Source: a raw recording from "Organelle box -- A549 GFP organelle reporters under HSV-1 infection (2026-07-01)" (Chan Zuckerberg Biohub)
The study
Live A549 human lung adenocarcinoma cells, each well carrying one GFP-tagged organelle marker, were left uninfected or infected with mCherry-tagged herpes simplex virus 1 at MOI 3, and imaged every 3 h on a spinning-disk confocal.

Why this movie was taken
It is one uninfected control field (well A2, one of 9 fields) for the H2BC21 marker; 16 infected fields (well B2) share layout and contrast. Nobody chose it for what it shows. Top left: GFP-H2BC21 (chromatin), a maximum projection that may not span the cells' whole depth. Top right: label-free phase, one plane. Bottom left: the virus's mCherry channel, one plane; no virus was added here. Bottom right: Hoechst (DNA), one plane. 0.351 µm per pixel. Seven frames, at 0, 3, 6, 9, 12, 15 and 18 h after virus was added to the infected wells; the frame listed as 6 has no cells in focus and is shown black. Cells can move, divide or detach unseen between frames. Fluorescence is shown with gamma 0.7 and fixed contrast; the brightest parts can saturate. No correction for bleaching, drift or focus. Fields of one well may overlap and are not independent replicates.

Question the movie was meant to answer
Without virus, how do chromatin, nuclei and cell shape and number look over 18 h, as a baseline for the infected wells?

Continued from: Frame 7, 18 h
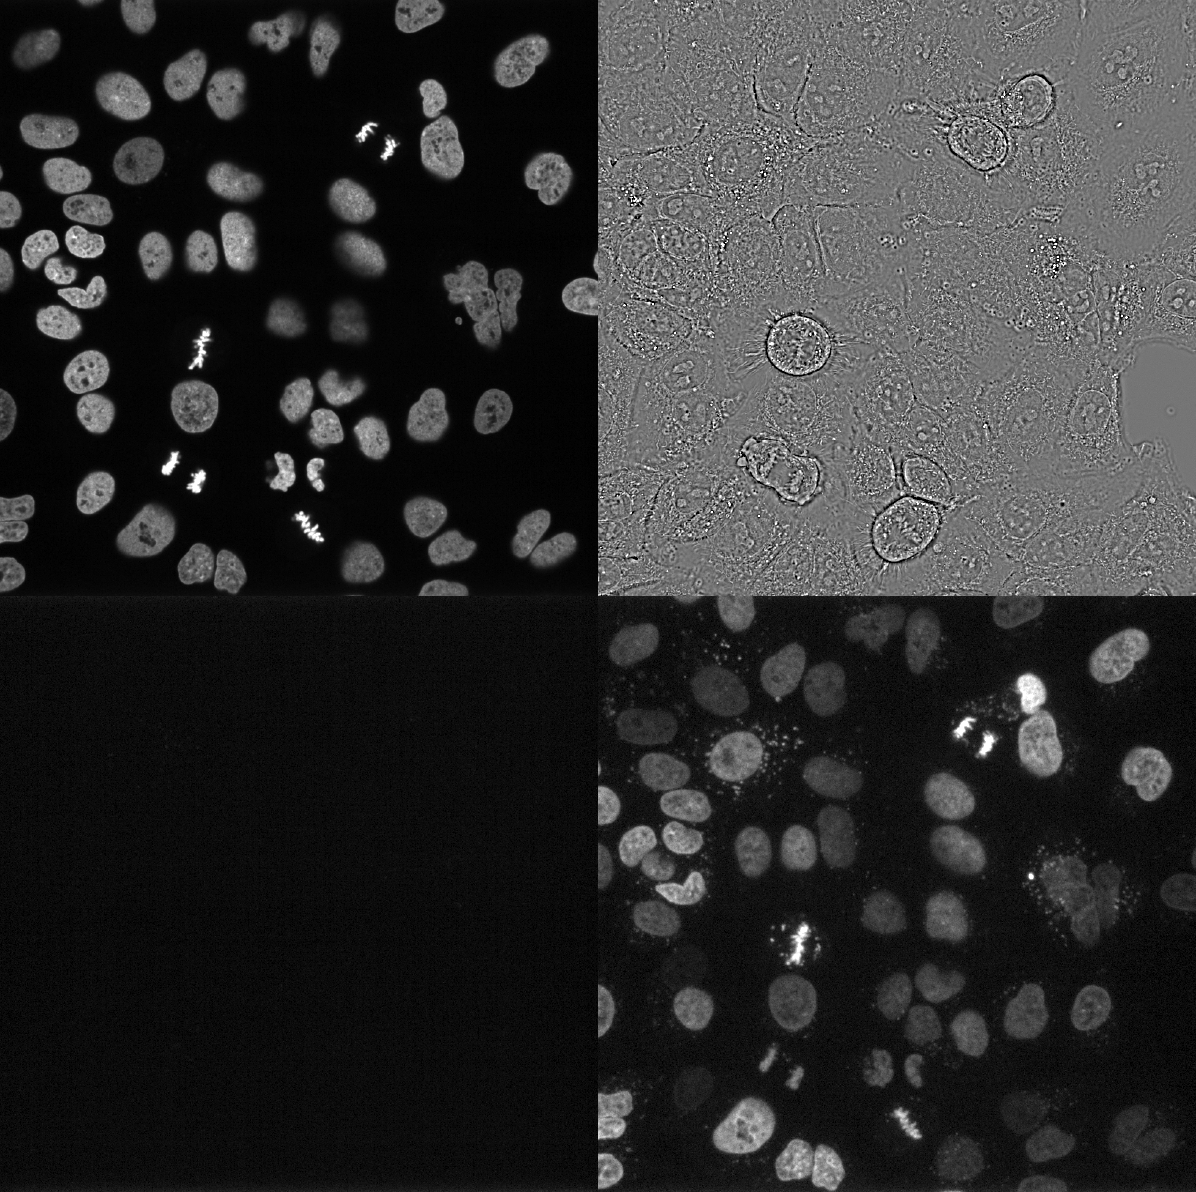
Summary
These A549 cells pack GFP-H2BC21 into nucleosomes, so the marker follows chromatin as it spreads in interphase and compacts in mitosis, while Hoechst reports the DNA independently. At 0 h a patchy sheet held roughly 40 nuclei and one mitotic cell, which had divided by 3 h. Another cell was probably in late anaphase or telophase at 6 h and had two interphase nuclei by 9 h. Coarse clumping at 6 and 9 h gave way to small pairs by the next frame, as expected of prophase. Two cells were in mitosis at 12 h and five at 18 h; the 15 h frame shows no cells. By 18 h roughly 65 nuclei or chromosome sets were present and bare substrate had fallen from about a quarter of the field to about 2%, probably by division, spreading and some migration. Abnormal nuclei varied: a vacuole-like body enlarged beside one until 6 h and was gone by 9 h, some ragged nuclei smoothed, and one multilobed nucleus never resolved. One Hoechst-bright cell shrank, then rounded without condensing its chromatin.

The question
The movie answers this partly. All six usable frames show that, without virus, most nuclei keep textured interphase chromatin with nucleolus-like gaps, nuclear number rises, and cells stay spread except mainly when dividing. Mitoses at 0, 12 and 18 h show that bright compacted chromatin and rounding occur without infection. Hollow (0–6 h), notched or crescent-like (12 h), lobed (0–18 h) and dimly labelled nuclei also occur, so none alone would indicate HSV-1. The thin peripheral ring of chromatin around an emptied interior, common in an infected field by 12 h, does not appear here. mCherry stayed empty throughout. The limits are one field, 3 h spacing, no 15 h view, changing focus (especially between 3 and 6 h), and counts that mix division with migration. Typical nuclear Hoechst also roughly halved over 18 h here, and fell likewise in three other uninfected fields, as dilution by division, loss or bleaching would produce. Hoechst brightness is too uneven and unsteady to serve as a DNA-content baseline, and H2B level also differs between cells.

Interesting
Hoechst level seems to be shared evenly at division but not reliably kept. Telophase masses and both anaphases had equal halves, and one sister pair stayed very dim from 9 to 12 h, with two matching dim nuclei nearby at 18 h. Yet three other probable sister pairs differed about two-fold at 12 h with similar H2B. A549 cells include a small fraction that exports Hoechst, about 1% in one study [PMC5354815], with raised ABCG2 transcripts [PMC2234429], so unequal efflux is plausible, but uptake and nuclear depth in a single plane could contribute. I am fairly confident of the mismatch, less of the cause. Lineage tracking with z-stacks, an ABCG2 inhibitor and a fixed DNA stain afterwards would test it.

The multilobed nucleus reshapes for 18 h with small chromatin bodies nearby and no visible division. It could be one fragmented nucleus or a multinucleate, possibly arrested cell. Its persistence is fairly clear, its structure uncertain. Lamin and membrane labels, z-stacks and a p21 or cell-cycle reporter would distinguish these.

Five cells are dividing at 18 h, against one or two in earlier frames. Three other uninfected fields show no shared 18 h rise; one has about as many divisions at 12 h. Chance clustering is therefore likeliest, though slower mitosis is not excluded. Anaphases argue against a complete metaphase block. Five-minute imaging of all nine fields, with and without Hoechst, would measure mitotic entry and duration.

